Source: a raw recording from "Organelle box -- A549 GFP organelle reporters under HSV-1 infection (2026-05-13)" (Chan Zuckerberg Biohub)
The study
Live A549 human lung adenocarcinoma cells, each well carrying one GFP-tagged organelle marker, are filmed uninfected or infected with mCherry-tagged herpes simplex virus 1 (HSV-1) at MOI 3, on a spinning-disk confocal.

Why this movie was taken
It is one field of the uninfected control (well A3; 9 control fields for this marker), to be compared with 16 infected fields (well B3). It was not chosen for what it shows. Four panels of one field: top left, GFP-LAMP1 (lysosome marker), maximum projection that may not span the whole cell depth; top right, label-free phase reconstructed from brightfield, one plane; bottom left, the virus's mCherry channel, one plane; bottom right, Hoechst (DNA), one plane. 0.352 µm per pixel. Eight frames, every 3 h from 0 to 21 h, timed from virus addition to the infected wells. Fluorescence is reduced in size, shown at gamma 0.7 with fixed contrast; the brightest parts can saturate. No correction for bleaching, drift or focus. Cells can move, divide or detach unseen between frames. Fields of one well may overlap.

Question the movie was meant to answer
Without virus, how do LAMP1 signal, cell shape and number, and nuclei look over 21 h, and what change occurs that cannot be attributed to infection?

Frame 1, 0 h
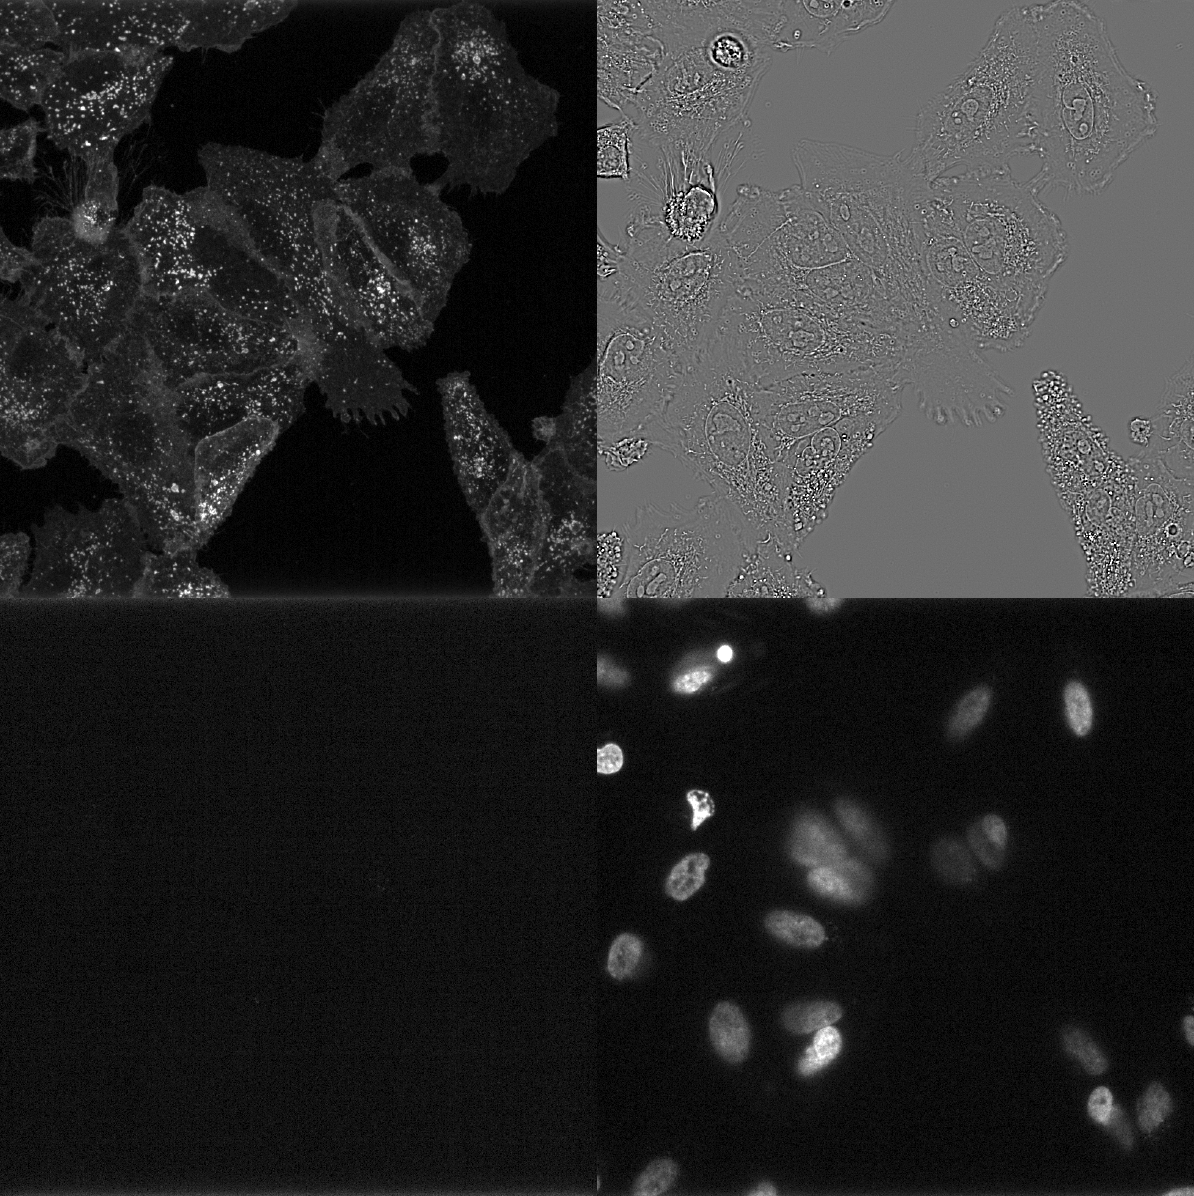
These are A549 cells, an epithelial cancer line from human lung, growing in islands with open ground between them. LAMP1 is a heavily glycosylated protein of the lysosomal membrane. It travels from the Golgi to late endosomes and lysosomes, partly by way of the cell surface, and lysosomes then move along microtubules between the cell centre and periphery. These wells received no virus, so the movie tests what lysosomes, shape and survival do from culture, density and imaging alone.

At the start most cells look healthy: they are flat and spread, with oval interphase nuclei and visible nucleoli. GFP-LAMP1 marks scattered puncta, denser near many nuclei, and a fainter signal outlines cell borders, probably tagged protein at the plasma membrane. Marker level and granularity differ between neighbours, and a finger-edged lamella reaches into free space. Several central nuclei overlap and blur, so cells there probably lie at different heights.

A few cells are already in trouble. One has rounded up at the upper left, leaving retraction fibres, and its DNA is bright, clumped and crescent-shaped, which suggests death rather than mitosis. Nearby, a compact, intensely Hoechst-stained sphere is probably a pyknotic remnant. No virus was added to this well, so this damage does not require HSV-1. The empty mCherry channel agrees but adds little at 0 h, before any virus could have made its reporter.

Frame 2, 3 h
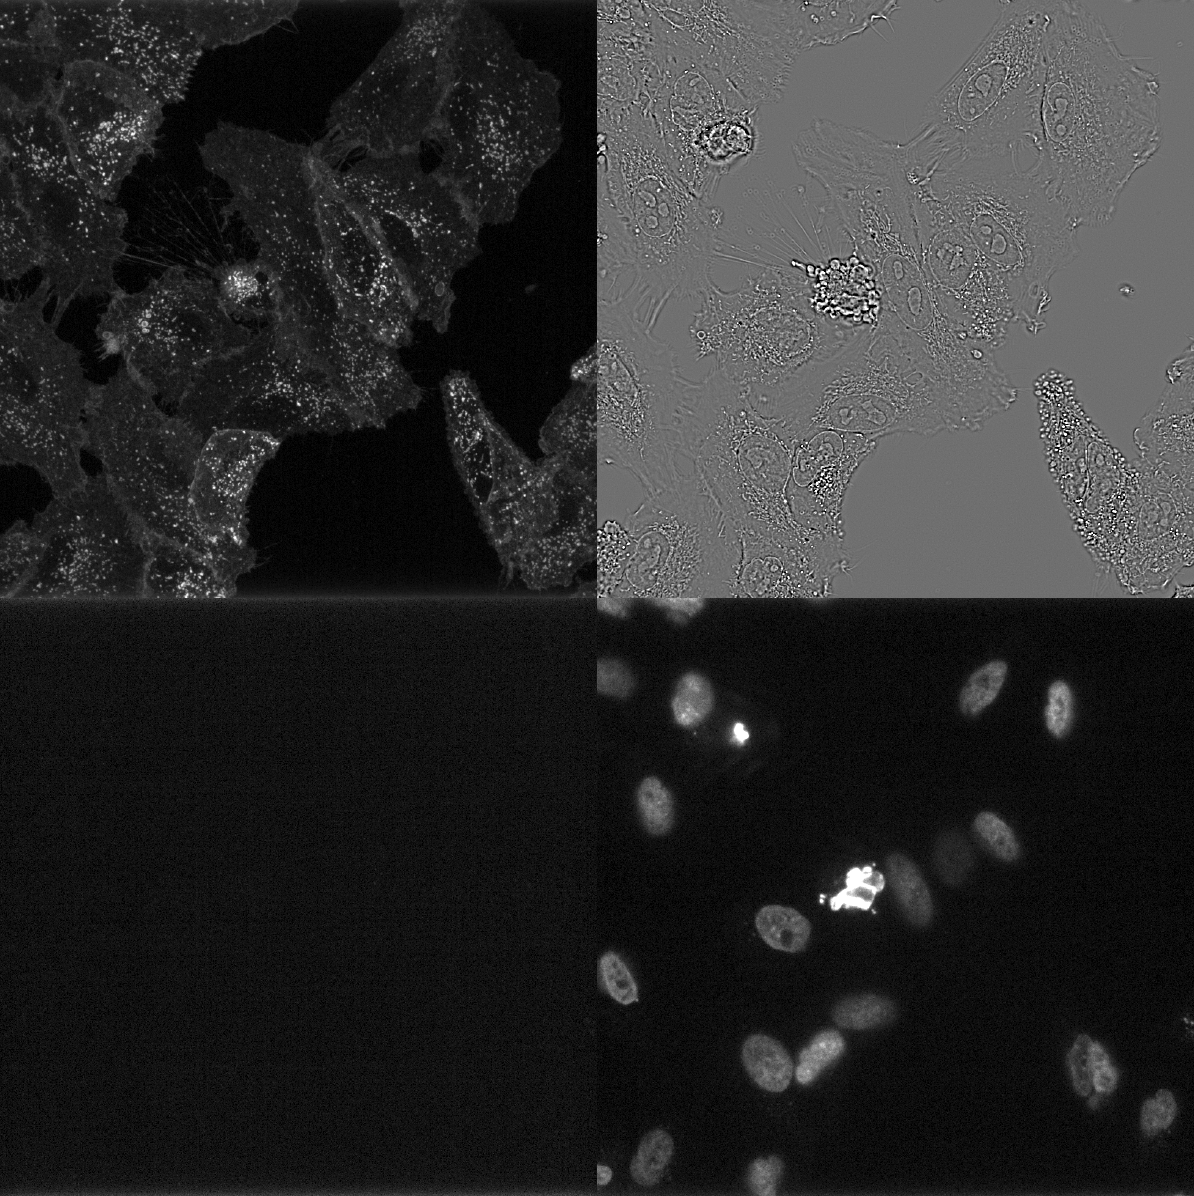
A cell in the middle of the island has died between frames, probably by apoptosis. It has shrunk into a cluster of blebs, its DNA has broken into intensely Hoechst-bright lumps with small outlying fragments, and GFP-LAMP1 is crowded into the collapsed body. Long retraction fibres fan across ground where a spread cell lay at 0 h, and the three overlapping central nuclei have become one intact nucleus beside the corpse, so this is most likely a newly dying cell. The corpse also carries far more bright Hoechst signal than the crescent-DNA cell did.

That rounded cell is gone from its old place. A smaller body with lobed, condensed DNA now lies on a living neighbour at the upper left; it could be the pyknotic remnant or the crescent-DNA cell, because it is equally far from both (about 29 µm), and a 3 h gap cannot decide.

Survivors keep moving and spreading: cells at the upper left close a gap while another opens between them and the centre, and the finger-edged lamella has a smoother margin. Their LAMP1 stays punctate, with no uniform redistribution of lysosomes. In this well without virus, death, clumped LAMP1 and fragmented nuclei arise anyway; culture stress or light damage are possible causes.

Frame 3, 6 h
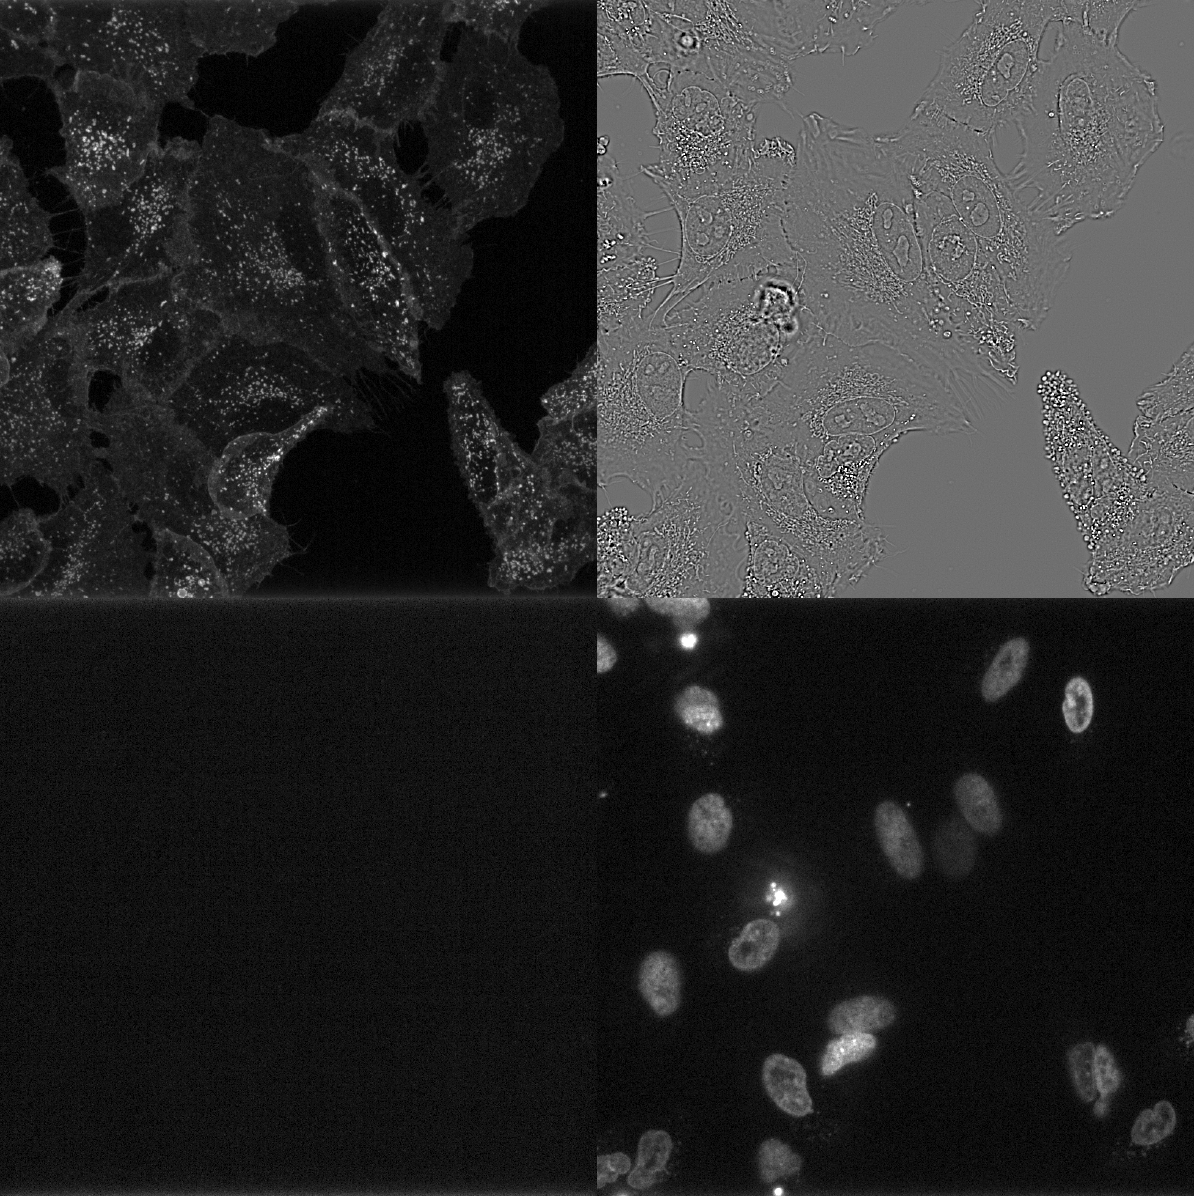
The living cells are reclaiming the ground left by the dead one. A neighbour to the left has moved its nucleus roughly 20 µm toward the centre and its spread body now covers the area where the retraction fibres lay. The broad central cell has also flattened over the spot where the corpse sat.

A smaller corpse-like body lies on the cell just to the left, with only a few bright DNA lumps. It is probably the same apoptotic cell, broken up and displaced by about 27 µm. No bright LAMP1 mass accompanies it, so the tagged protein may have been lost or degraded, or the body may sit above the imaged depth; its out-of-focus Hoechst halo suggests that it sits high. Whether the living cell is engulfing it cannot be told. The small condensed body at the upper left has left its position; a similar sphere near the upper edge may be it.

Movement loosens contacts too: gaps open along the left, bridged by thin fibres, and a lower cell pulls out a LAMP1-rich tail. Survivors' lysosomes remain punctate, often juxtanuclear, and mCherry stays empty.

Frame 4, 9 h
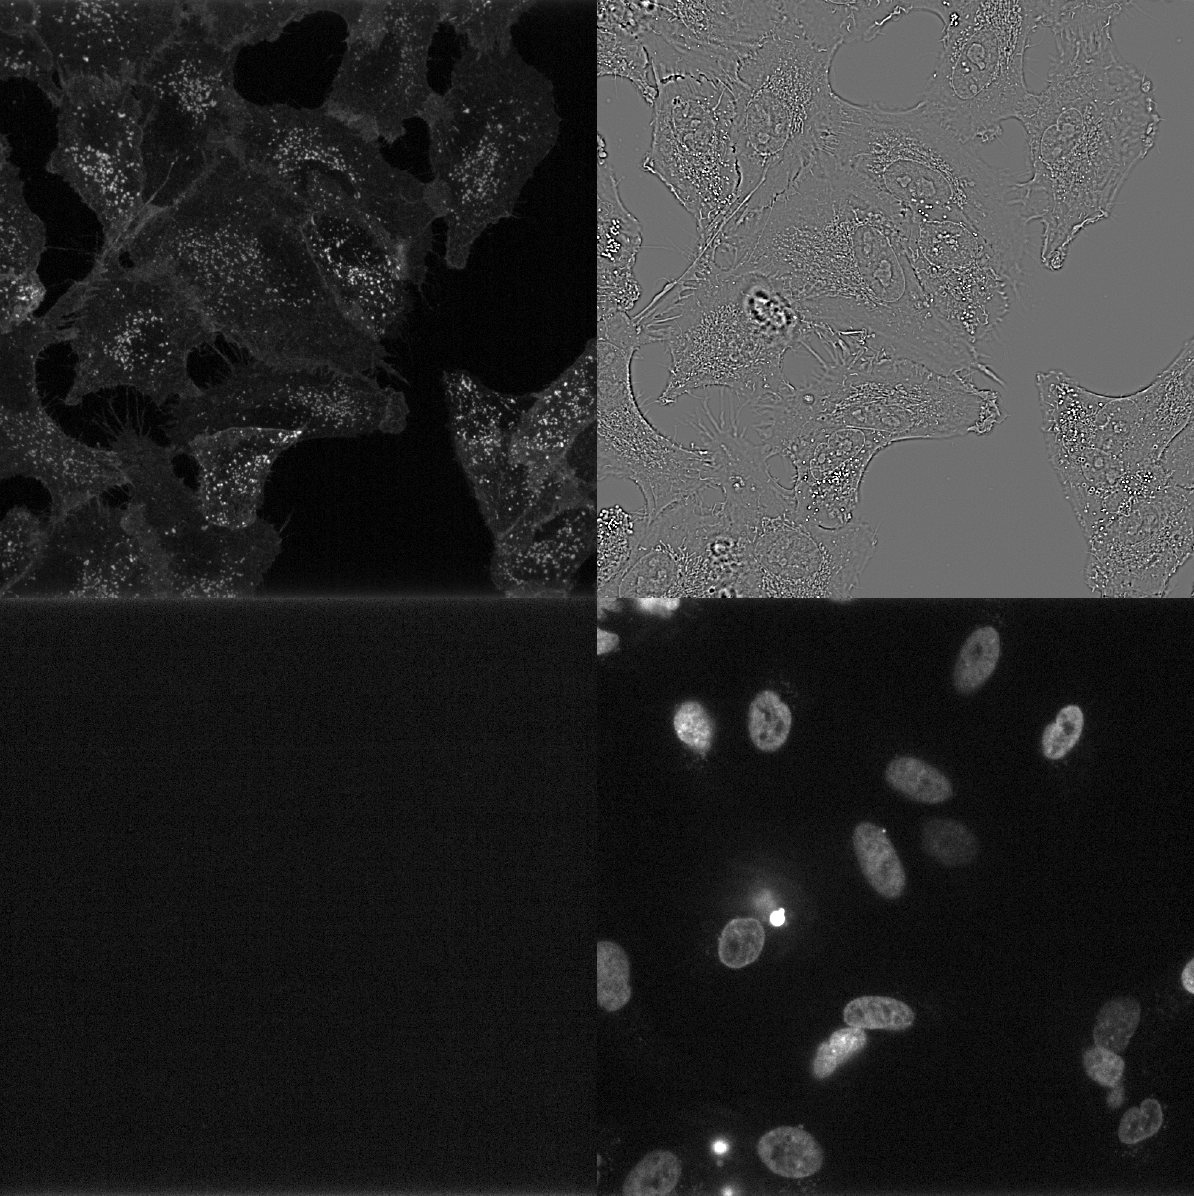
The island is now rearranging mainly by migration, and no cell is caught dying or in mitosis. One left-hand cell has probably crawled about 42 µm up between its neighbours: its nucleus has left its former place, one now lies beside the upper-left cell, and long fibres trail toward the old site. Such fibres usually form when the rear retracts before all its adhesions release. Cells at the left edge and below have also pulled apart, widening gaps that thin fibres span.

In the centre, a nucleus has moved about 23 µm and turned, with LAMP1 puncta gathered around it. The narrow, LAMP1-bright cell beside it has become broader, so lysosome layout follows cell shape.

The corpse stays on the same living cell, but its DNA lumps are now one intense sphere plus a blurred mass. Further condensation or a focus change could explain this; engulfment remains unproven. Near the lower edge two pyknotic bodies now lie where one showed at 6 h, and only one of the two living nuclei seen there at 6 h remains. A body may have drifted in and a cell crawled out, but a death here between frames is possible. mCherry remains empty.

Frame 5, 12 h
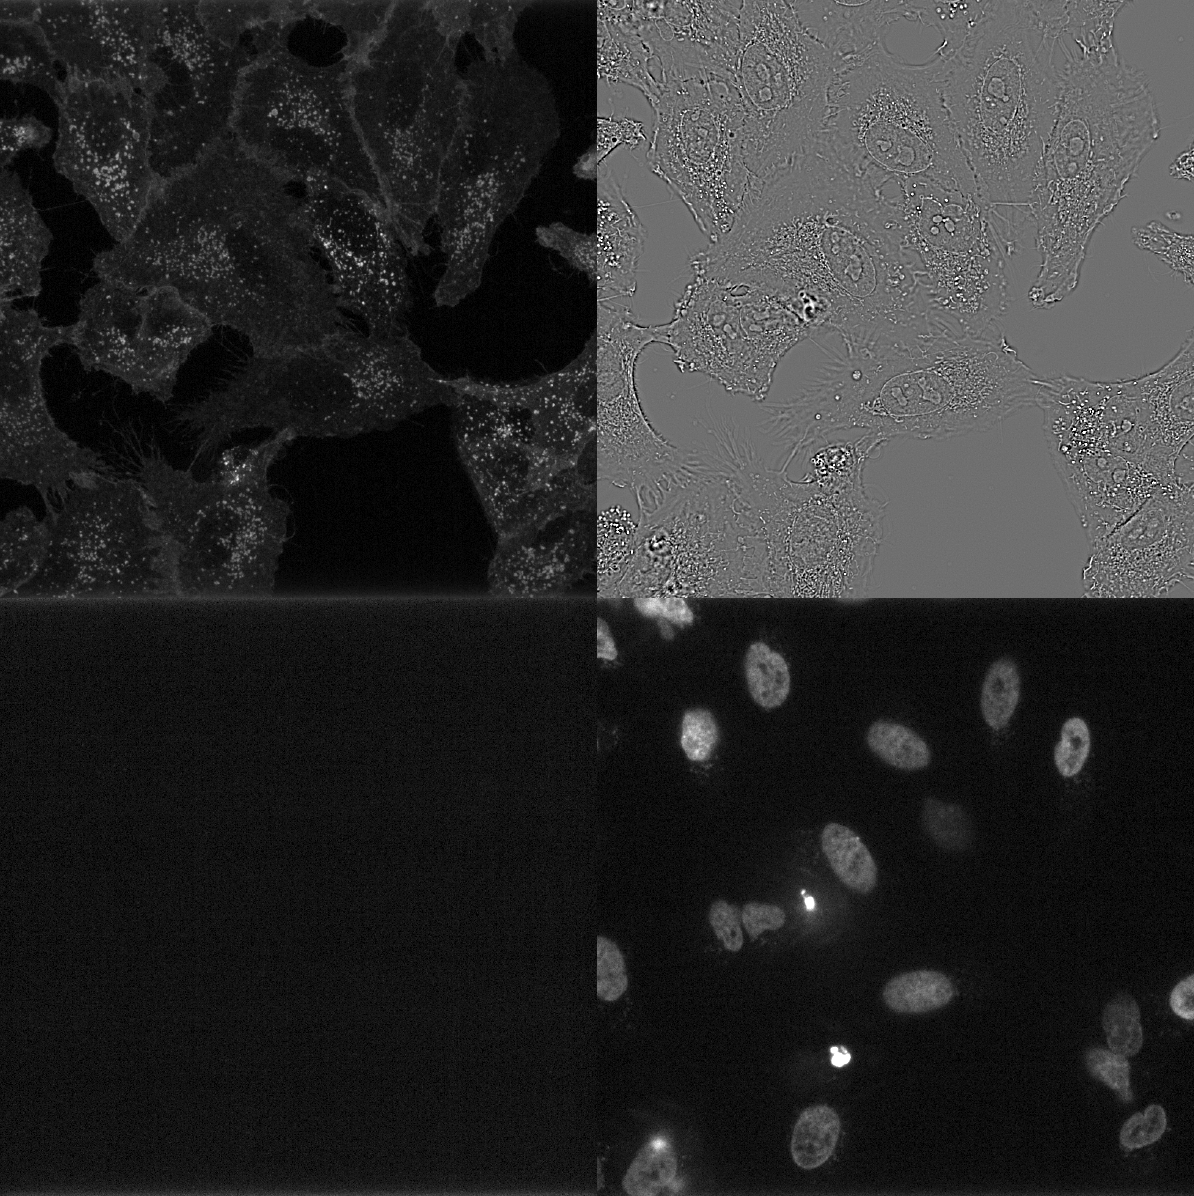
One cell has died and another has probably divided, both without virus. The LAMP1-bright cell below the centre, spread and with an intact nucleus at 9 h, has collapsed into a small granular body. Its DNA is now a tight cluster of intensely Hoechst-bright lumps, and its LAMP1 is reduced to a small bright cluster with less than a third of the former total. This fits apoptosis, in which nucleases cut the chromatin and the cytoskeleton contracts, but no marker here confirms it.

The cell that carried the old corpse now shows two smaller, irregular nuclei side by side where there was one, with a LAMP1-lined border between them. They are probably early G1 daughters; mitosis itself fell between frames. The corpse now lies at the edge of this pair, against the central cell. Mitotic rounding could have shifted it, and its mobility weakens the case for stable engulfment by that cell.

Migration continues: the cell above the newly dead one has stretched to the right, carrying its nucleus about 16 µm, and now touches the right-hand island, while gaps at the top shrink. Survivors' LAMP1 stays punctate, but the brightest puncta have dimmed by more than a third since 0 h; bleaching or real loss could explain that. mCherry stays empty.

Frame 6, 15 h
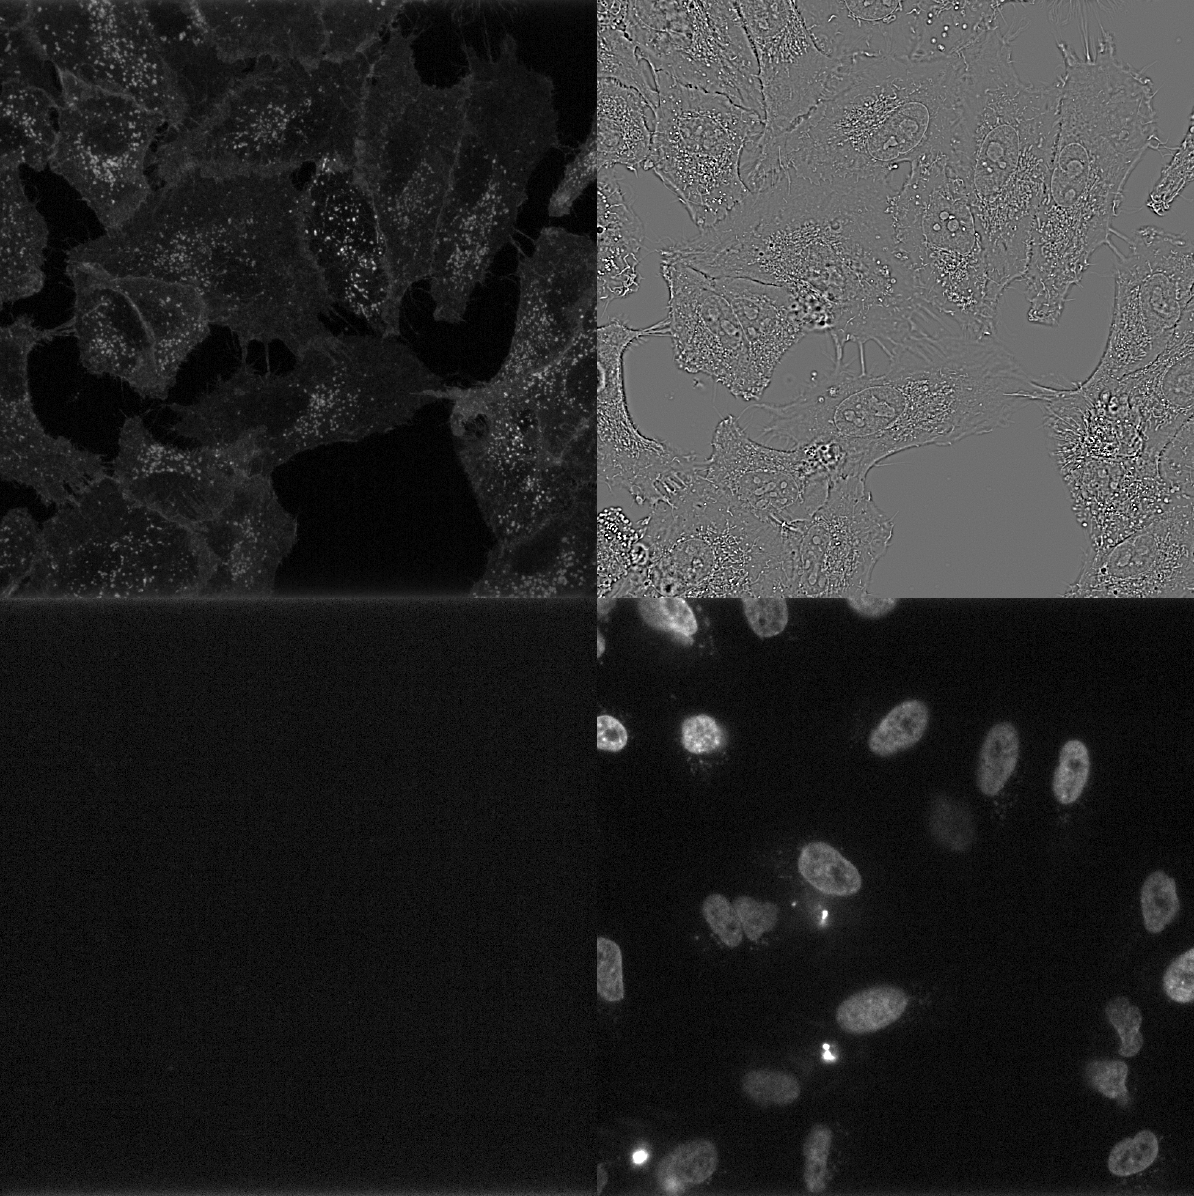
The two corpses are breaking down further while living cells divide and exchange neighbours. In the cell that died by 12 h, the area of intensely Hoechst-bright material has more than halved. The older corpse now has smaller lumps and a separate fragment, pressed against the central cell. DNA digestion or engulfment by neighbours could explain this, as could dispersal or fragments leaving the imaged plane.

The earlier probable daughters remain paired, and the LAMP1-lined border between them is sharper, which strengthens the case for division. A second division has probably occurred below them. Where one large nucleus lay beneath the newer corpse, there are now two of about 230 µm² each in place of one of 375 µm², sharing the same total Hoechst signal in this plane, and one of the new cells borders the corpse. No other nearby nucleus has left its place, so a cell crawling in is less likely, though mitosis was not seen.

The stretched cell has reversed: its nucleus moved about 18 µm left, leaving thin fibres toward the right-hand island, where another cell has entered. Faint Hoechst dots near several nuclei coincide with LAMP1 puncta, probably dye or DNA held in lysosomes. Most survivors' LAMP1 stays punctate, and mCherry stays empty.

